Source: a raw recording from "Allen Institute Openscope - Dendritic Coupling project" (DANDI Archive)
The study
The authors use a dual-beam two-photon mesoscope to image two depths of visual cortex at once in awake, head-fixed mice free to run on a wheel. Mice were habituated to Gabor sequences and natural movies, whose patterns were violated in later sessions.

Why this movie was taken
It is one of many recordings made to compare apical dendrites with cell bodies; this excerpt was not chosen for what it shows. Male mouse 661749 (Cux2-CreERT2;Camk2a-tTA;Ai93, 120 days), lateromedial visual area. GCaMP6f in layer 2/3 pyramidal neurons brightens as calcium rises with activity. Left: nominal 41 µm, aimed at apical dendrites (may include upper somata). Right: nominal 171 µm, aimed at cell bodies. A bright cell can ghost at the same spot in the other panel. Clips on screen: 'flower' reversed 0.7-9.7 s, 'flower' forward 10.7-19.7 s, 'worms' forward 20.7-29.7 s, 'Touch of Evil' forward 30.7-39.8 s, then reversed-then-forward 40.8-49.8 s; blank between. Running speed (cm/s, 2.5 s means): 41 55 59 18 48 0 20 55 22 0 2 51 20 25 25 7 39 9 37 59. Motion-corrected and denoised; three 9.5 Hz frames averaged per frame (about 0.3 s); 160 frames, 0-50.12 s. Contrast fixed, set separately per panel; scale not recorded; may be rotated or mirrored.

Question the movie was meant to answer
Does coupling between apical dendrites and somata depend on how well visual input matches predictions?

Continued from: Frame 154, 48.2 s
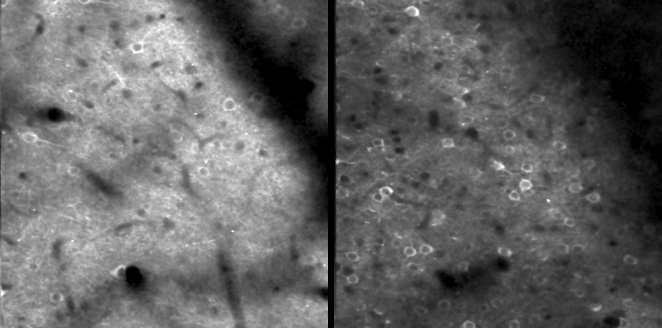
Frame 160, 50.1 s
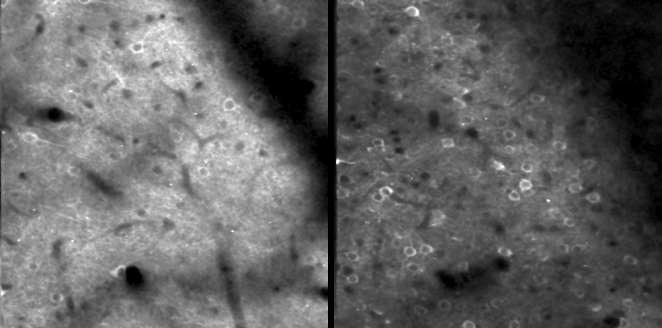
A pyramidal neuron cut off by the deep plane's field edge probably fires a burst about 8 s into the last clip, while the rest of the layer stays quiet. Its tapering process and the thicker knob at its base, probably a proximal dendrite leaving a soma just outside view, brighten together by 49.2 s, peak around 49.5 s and are clearly dimmer by 50.1 s. A fainter oblique process rising from its tip, ending in a small bright spot, lights in step with it, so it may be a branch of the same dendrite. The rise precedes the blank at 49.8 s, so clip offset did not start it. Back-propagating spikes could load this dendrite, but local input could too, and the soma is not visible to decide.

A short neurite segment near a pair of ringed cells lights at 49.2-49.5 s, with no sign that it belongs to the same cell.

The shallow bead row has dimmed but is still visible at 50.1 s, so its activity outlasts every deep burst in these seconds. Fast running and the clip's end evoke no broad somatic response. No deep burst in this excerpt could be matched to its own tuft, so the coupling question stays open.

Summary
Layer 2/3 pyramidal neurons of the lateromedial area combine local and feedback input across their dendrites, and calcium enters when they spike or when dendrites are strongly driven. Over 50 s this population stayed sparse. Deep somata burst singly or in small groups (2.5, 4.7-5.0, 12.0-12.6, 15.4, 16.1, 24.9, 27.7, 29.9, 33.7, 36.2, 37.2, 40.5 and 42.9 s), usually clearing most of their calcium within about one second while neighbours held level. Several cells fired repeatedly. Shallow processes had their own local events: a branch at 7.6 and 41.9 s, changing strands at 16.4-18.0 s, and bead rows from about 36 and 46 s that are probably axons. The strongest event was an upper neuron that loaded its soma and dendrite from about 22.7 s, was still filled at 24.3 s and recovered by about 26.5 s. Fine processes along one deep edge lit together at 11.0, 20.5, 41.0 and 46.3 s. Resting brightness swung by several per cent in both planes together, falling at some accelerations (17.5, 47.5 s) and rising at one slowdown (37.5 s). Swings as large occur in another recording of a nearly still mouse, so running need not be their cause. Faint glows under a tenth of the peak, starting about 3 s before many bursts, look like denoising spread and should not be read as activity.

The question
This movie does not answer it. No deep burst could be matched to its own tuft: when deep somata peak, as at 37.5 s, the shallow plane shows only a bead row that lit earlier and is probably axonal. Such axons of other labelled cells could contaminate tuft measurements. The one clear soma-dendrite pair, the upper neuron at 23.0-24.3 s, lies within the shallow plane, close to its soma, and fired during forward 'worms', so it has no violated counterpart. Bursts occurred during both forward and reversed clips, and the few transition-timed structures lit before both kinds. An answer needs traced soma-tuft pairs, repeated expected and violated trials, stated habituation history and faster sampling.

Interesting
1. One deep cell brightened in or beside all five blanks whose end falls within the excerpt (0.6, 10.4, 20.8, 30.6 and 40-41 s), and a distant knot of puncta near four (0.6, 11.0, 31.2 and 41.0 s). Nothing else in either plane aligned as well, and no other phase of the 10 s cycle did. This could be a response to the screen going blank or changing luminance, or anticipation of the next clip. The timing is clear, but the structures were picked out afterwards, responses varied severalfold and the last rise began slightly before the blank, so confidence is moderate. Varying blank length over many trials would separate these ideas.

2. The edge processes rose and fell in step and fan out as if from one point outside the field. They are probably dendrites of one unseen neuron, loaded together by its spikes. Confidence is moderate; shifting the field to find the soma, or a z-stack, would decide.

3. The upper neuron's side branch lost calcium by 24.0 s, while its soma stayed filled at 24.3 s. Higher membrane-to-volume ratio could speed dendritic clearance. The order is clear, but saturation makes the cause only moderately certain. Fitting unsaturated decays across many cells, or blocking extrusion in slices, would test it.

